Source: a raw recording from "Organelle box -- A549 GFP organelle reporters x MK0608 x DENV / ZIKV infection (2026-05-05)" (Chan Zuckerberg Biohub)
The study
Live A549 human lung adenocarcinoma cells, each well carrying one GFP organelle marker and one mCherry virus reporter, are imaged in 3D every 6 h, uninfected or infected with dengue or Zika virus, with the antiviral MK-0608 (blocks viral genome replication) or its solvent DMSO.

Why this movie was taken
It is one of 16 fields from well E2, uninfected with DMSO, the vehicle control without virus. Companion wells with this marker are uninfected with MK-0608 and Zika-infected with DMSO. Fields may overlap and are not independent replicates. Top left: GFP-SEC61B (endoplasmic reticulum), maximum projection that may not span the whole cell depth. Top right: label-free phase, one plane. Bottom left: mCherry pAL17, a Zika translocation sensor; from general knowledge, such sensors are anchored in the endoplasmic reticulum and enter the nucleus once cut by viral protease. Bottom right: merge, GFP green, mCherry magenta. Only 4 frames, 0, 6, 12 and 18 h after the first; 0.353 µm per pixel. Gamma 0.7, fixed contrast, brightest parts can saturate; no bleaching, drift or focus correction. Cells can move, divide or detach unseen between frames.

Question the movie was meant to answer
Without virus, where are the two reporters in the cells, and do their distribution, brightness or the cells themselves change over 18 h?

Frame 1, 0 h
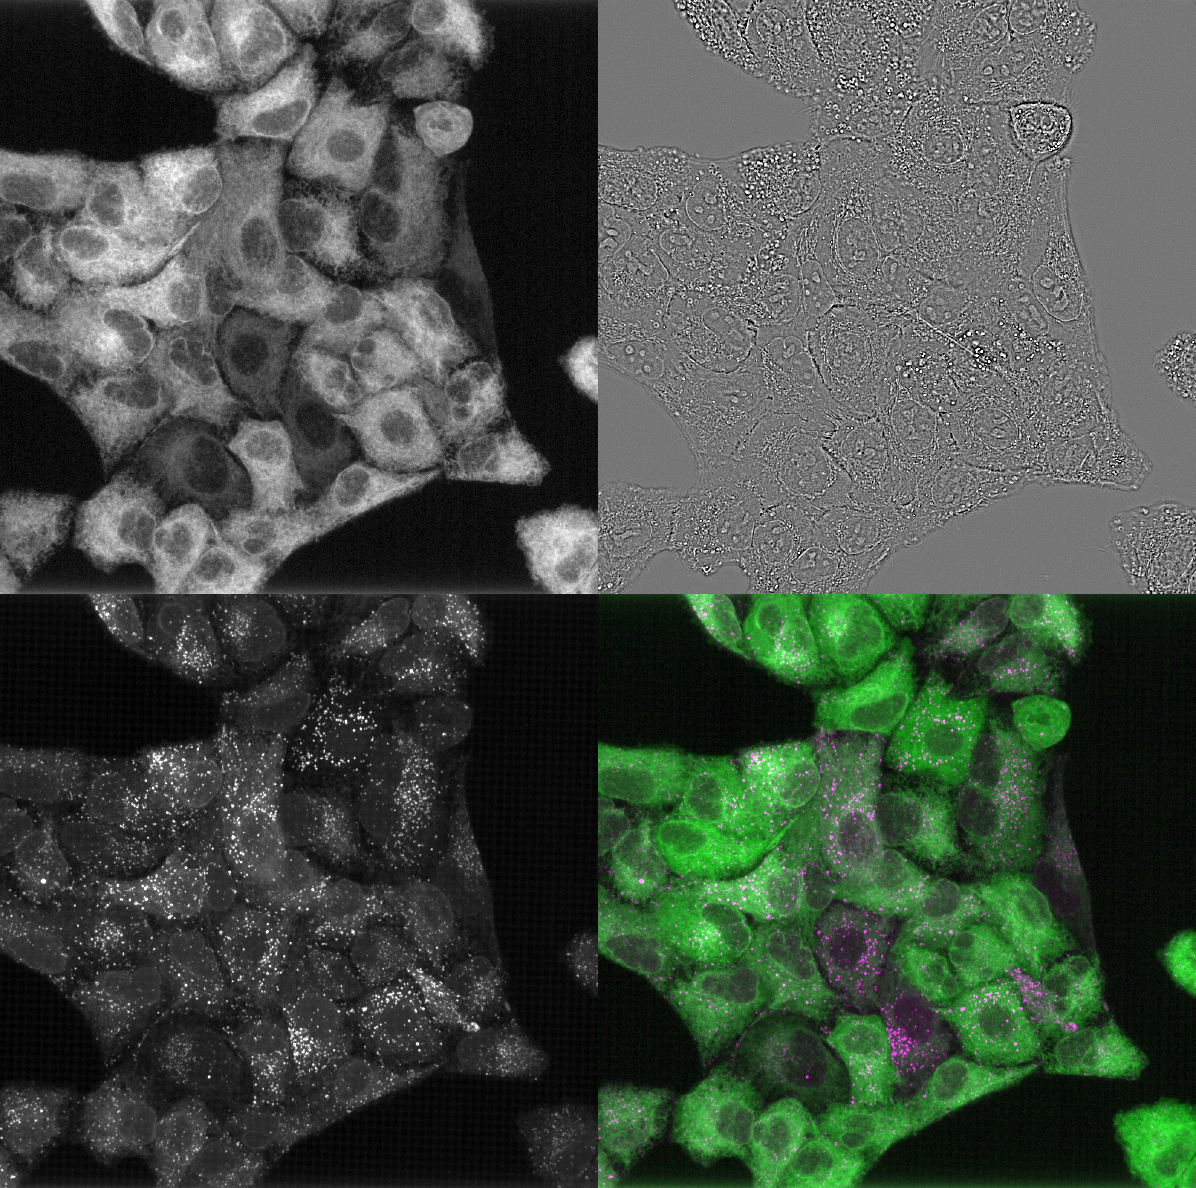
These A549 lung carcinoma cells grow as an epithelial island, and each reports on its endoplasmic reticulum in two ways. SEC61B is a tail-anchored subunit of the translocon, the channel that passes new proteins into the ER, so its GFP tag marks ER membrane. The pAL17 sensor is probably tethered to the same membrane. Flaviviruses replicate on the ER, and in infected cells their protease would cut the tether and send mCherry into the nucleus. With only DMSO and no virus, this well tests whether both reporters stay put over 18 h.

At the start the ER looks intact: SEC61B fills the cytoplasm, thins into a lacy network at some cell edges and outlines dark nuclei, as expected because the nuclear envelope is continuous with the ER. Its level differs widely between neighbours, probably through unequal expression. The sensor shows a faint cytoplasmic haze with some nuclear rims, and no nucleus stands out as strongly filled, consistent with an uncut sensor. Its brightest signal is in puncta, often clustered beside nuclei, without matching SEC61B spots. These may be lysosomes, where mCherry resists degradation, or aggregates; no marker here distinguishes them.

Most cells are spread and joined, with clear nucleoli in phase. One rounded cell at the margin is probably in mitosis: SEC61B is excluded from an irregular central patch with no nuclear rim around it, as in other dividing human cells, where the ER is cleared from the chromosome and spindle zone (PMC9066052).

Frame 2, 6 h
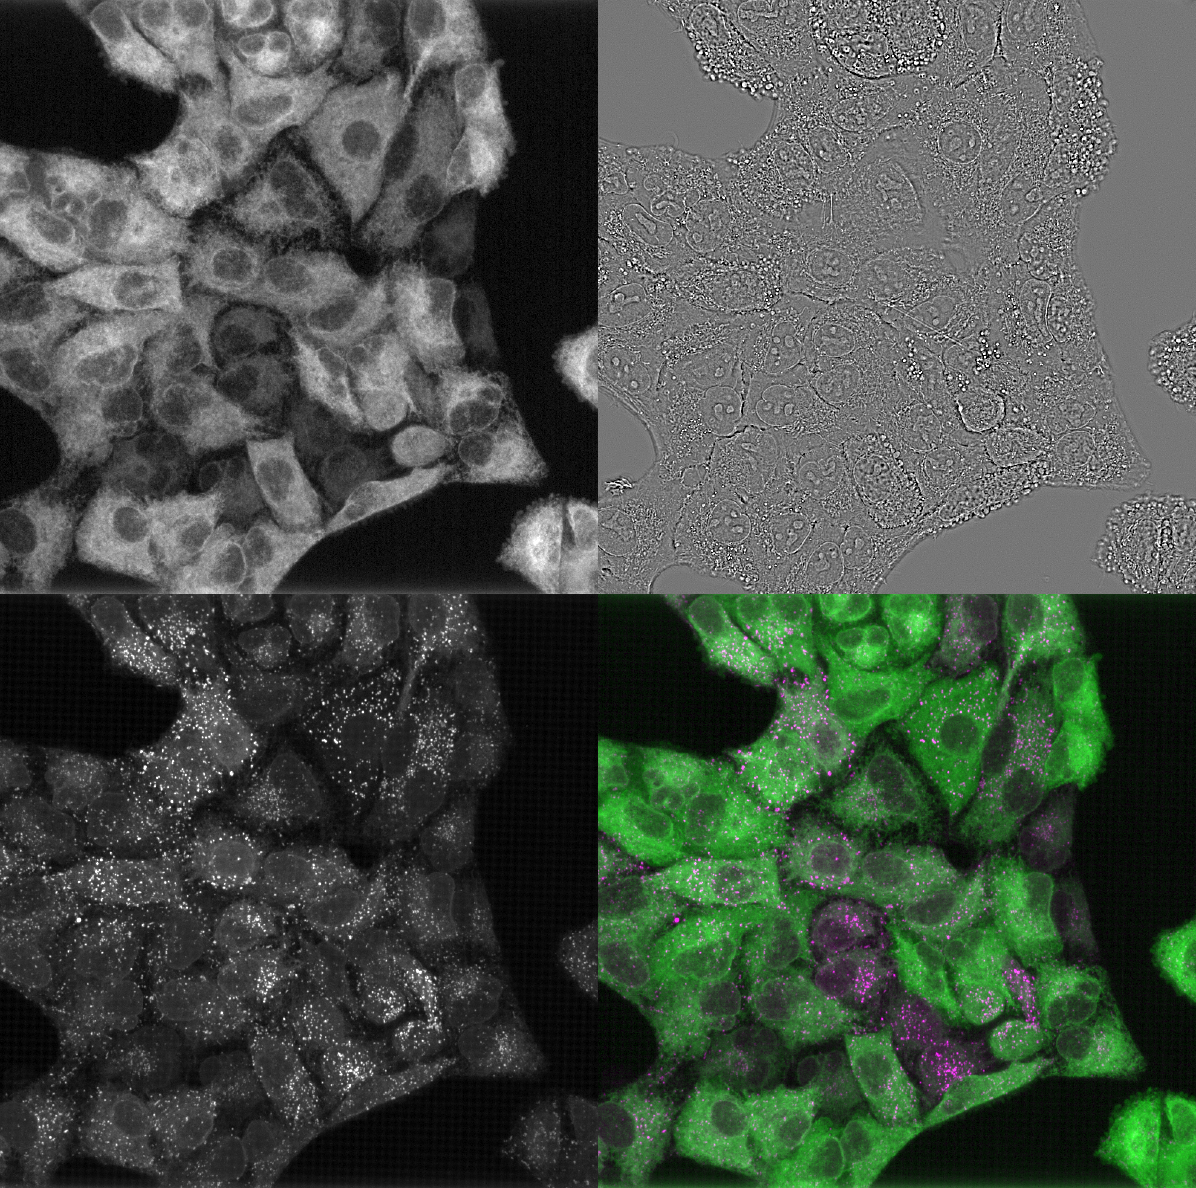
The uninfected island is proliferating and rearranging, with no sign that the sensor is being cut. The freshest evidence lies near the lower outer corner, where a spread, SEC61B-bright cell with coarse puncta has given way to two compact, phase-bright cells lying side by side, each with the same puncta. They are probably sisters that have just divided and not yet respread. The central cell poor in SEC61B and rich in puncta likewise now has two adjoining cells of the same profile in its place, a neighbour of that type has probably also become two, and a bright pair sits where the rounded marginal cell was, which supports mitosis there. Several divisions in 6 h would fit A549 cells, which double in about a day. The matching pairs suggest that daughters inherit both reporter level and puncta, so low SEC61B is probably a stable expression difference rather than ER damage.

SEC61B still forms a continuous network with nuclear rims in the spread cells. The puncta persist, mostly outside nuclei. A modest sensor haze lies over nuclei, about level with the cytoplasm, as at 0 h. ER projected above the nuclei cannot fully explain it, because SEC61B over the same nuclei falls to about 60% of its cytoplasmic level; a little soluble or unanchored mCherry, or background, may add to it. Cells have also spread into gaps at the island's edge, advancing up to about 13 µm into the upper one.

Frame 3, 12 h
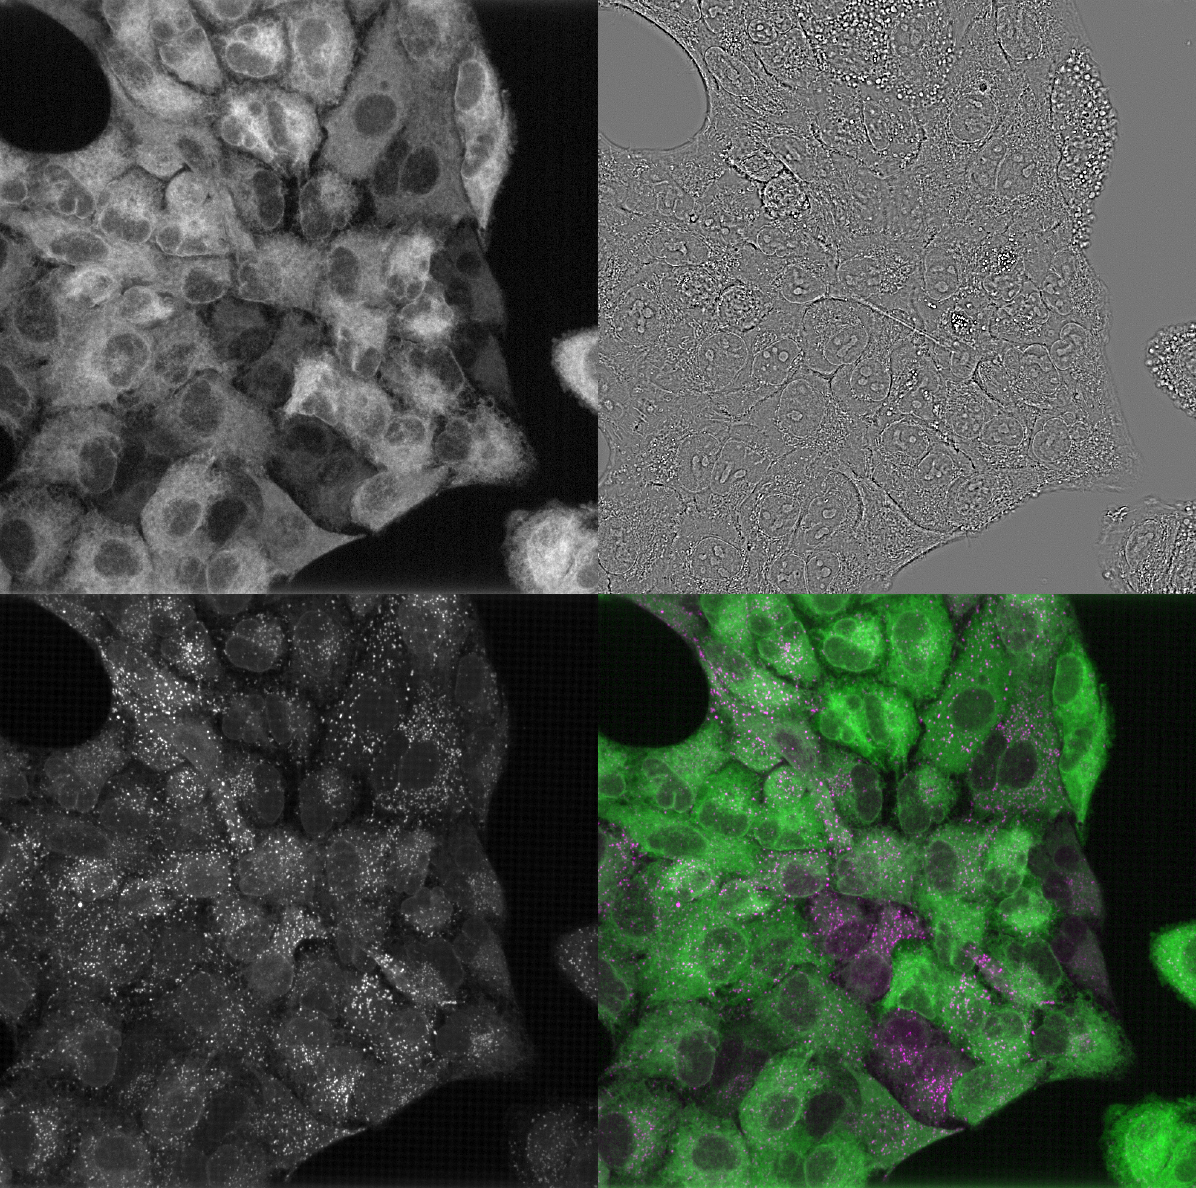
The island is closing its gaps while continuing to divide, and the sensor still looks uncut. Cells have advanced about 24 µm into the upper gap from the island's inner side and filled most of the one below it, while the isolated cells on the opposite side barely moved, so this is migration and spreading rather than stage drift. The low-SEC61B cells at the free edge have also flattened and widened.

The compact sister pair near the outer corner has respread, with coarse puncta still clustered there and nuclei again dark and rimmed, so its ER has returned to interphase form. Beside the upper gap, a small round granular cell now lies against a second compact, phase-bright cell, near where one granular SEC61B-bright cell sat before; they are probably another newly divided pair. The triangular cell with lacy ER margins is replaced by two smaller, similarly dim cells, probably its daughters. The central low-SEC61B pair has flattened from a compact shape yet keeps its low GFP and abundant puncta, supporting stable expression differences.

SEC61B still forms networks and nuclear rims throughout. Sensor puncta remain mainly cytoplasmic and no nucleus fills strongly, so division and migration alone have not produced an infection-like signal here.

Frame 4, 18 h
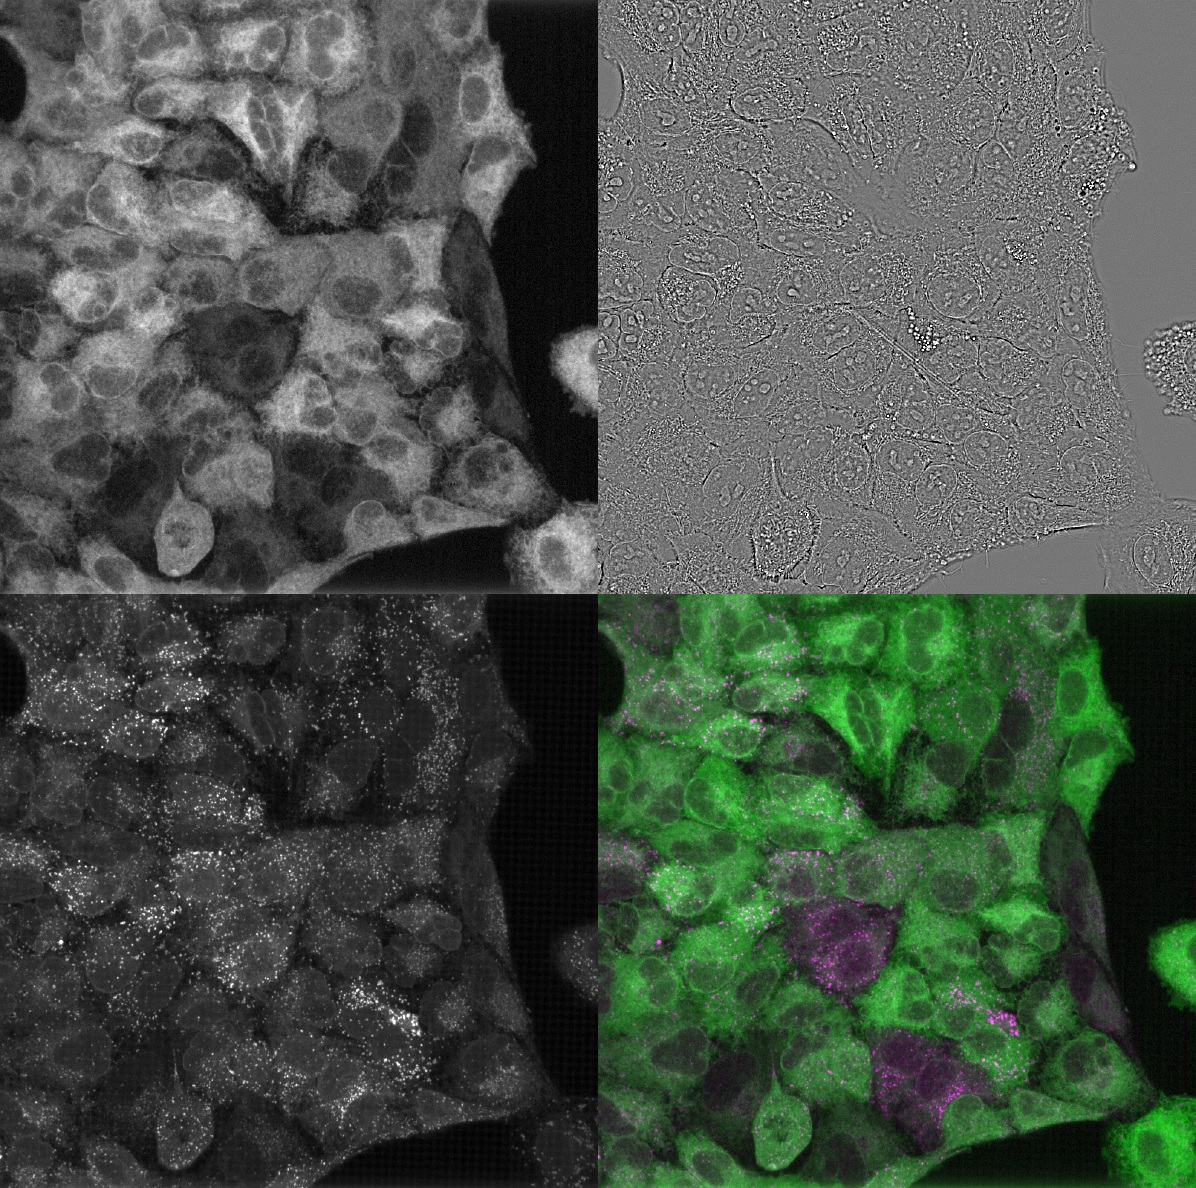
The island is still spreading, and after 18 h without virus both reporters keep the places where they began. Cells have covered most of the remaining upper gap in view, advancing about 30 µm, and the lower outer corner has reached isolated neighbours that barely moved. Dim cells along the free edge have stretched parallel to it, probably under tension along the margin.

A SEC61B-bright cell near the lower edge has rounded into a teardrop with a trailing process. SEC61B is cleared from an irregular patch at its centre with no nuclear rim, like the rounded cell at 0 h, so it is probably in mitosis with a retraction fibre, though its outcome lies beyond the movie. No compact pair remains where the round granular cell was, and spread, granular cells occupy the site, so that pair more likely respread than detached.

SEC61B keeps its network, nuclear rims and cell-to-cell differences, including thin lacy ER where cells flatten. Its average level in cells is about 13% lower than at 0 h, as spreading could produce. Sensor puncta remain mainly cytoplasmic, and a dense strip of them present since 0 h persists near the lower outer cells. Puncta stand out about 20% less than at the start while the diffuse haze is unchanged; dilution, bleaching or focus could explain this. No nucleus fills strongly, consistent with an uncut sensor and a stable baseline of location for comparison with infected wells.

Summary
In uninfected A549 cells, SEC61B marks a continuous ER and nuclear envelope. The sensor is presumably held on the same membrane until viral protease releases it. At 0 h, SEC61B filled the cytoplasm and outlined dark nuclei, and one rounded marginal cell was probably in mitosis, its ER cleared from the centre. The sensor formed a faint haze, some nuclear rims and many brighter puncta. By 6 h, a compact sister pair had replaced one coarse-puncta cell, and two similar cells had replaced a central SEC61B-poor one. By 12 h, that compact pair had respread with nuclear rims, another probable pair had appeared, and cells had advanced about 24 µm into the upper gap. By 18 h, they had advanced about 30 µm more, one outer corner had met isolated neighbours, and a SEC61B-bright cell had rounded, probably in mitosis. The ER thus kept or regained its network through spreading and probable divisions. Puncta stayed mainly cytoplasmic, and no nucleus filled strongly with mCherry.

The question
Largely answered for this field. All four frames place SEC61B in a cytoplasmic network and nuclear rims, and the sensor in haze, rims and puncta. Sensor signal over sampled nuclei stays about level with the cytoplasm (median ratio 0.95 to 0.99), while SEC61B there is about 0.6, so overlying ER cannot be its only source; a little unanchored mCherry or background is possible. SEC61B falls about 13% on average and puncta contrast about 20%, while sensor haze is flat. Two uninfected companion fields, one with MK-0608, also show dimming, so it is not particular to this field; spreading, dilution, bleaching and focus are not separated. The cells change more: they migrate, flatten and probably divide, raising cell cover from about 70% to 87% of the field. The sensor can respond: in two Zika-infected companion fields many nuclei fill brightly by 12 to 18 h, about 20 to 30 per field at 18 h, against none by the same measure here. An uncut sensor is therefore the likely reading, though low-level cleavage is not excluded.

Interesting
1. Sensor puncta lack matching SEC61B spots and persist from 0 to 18 h. They could be lysosomes, since mCherry resists their acid and proteases (PMC10085801), or aggregates. I am confident they persist as a population, but not what they are. LysoTracker or LAMP1 staining, and sensor-negative cells to exclude autofluorescence, would test this.

2. A few neighbouring cells stay SEC61B-poor yet puncta-rich, including the central pair after its probable division. This suggests heritable expression differences, such as reporter integration or silencing, with moderate confidence because tracking crosses 6 h gaps. Frequent imaging, then sorting and regrowing dim cells with an endogenous SEC61 stain, would separate reporter loss from real ER differences.

3. Some cells, including an isolated one and others at the upper outer margin, hold dense refractile granules in phase while neighbours have few. These may be lipid droplets, vacuoles or the lamellar bodies known in A549 cells. Their presence is clear, their identity a guess. BODIPY, ABCA3 staining or electron microscopy could decide.

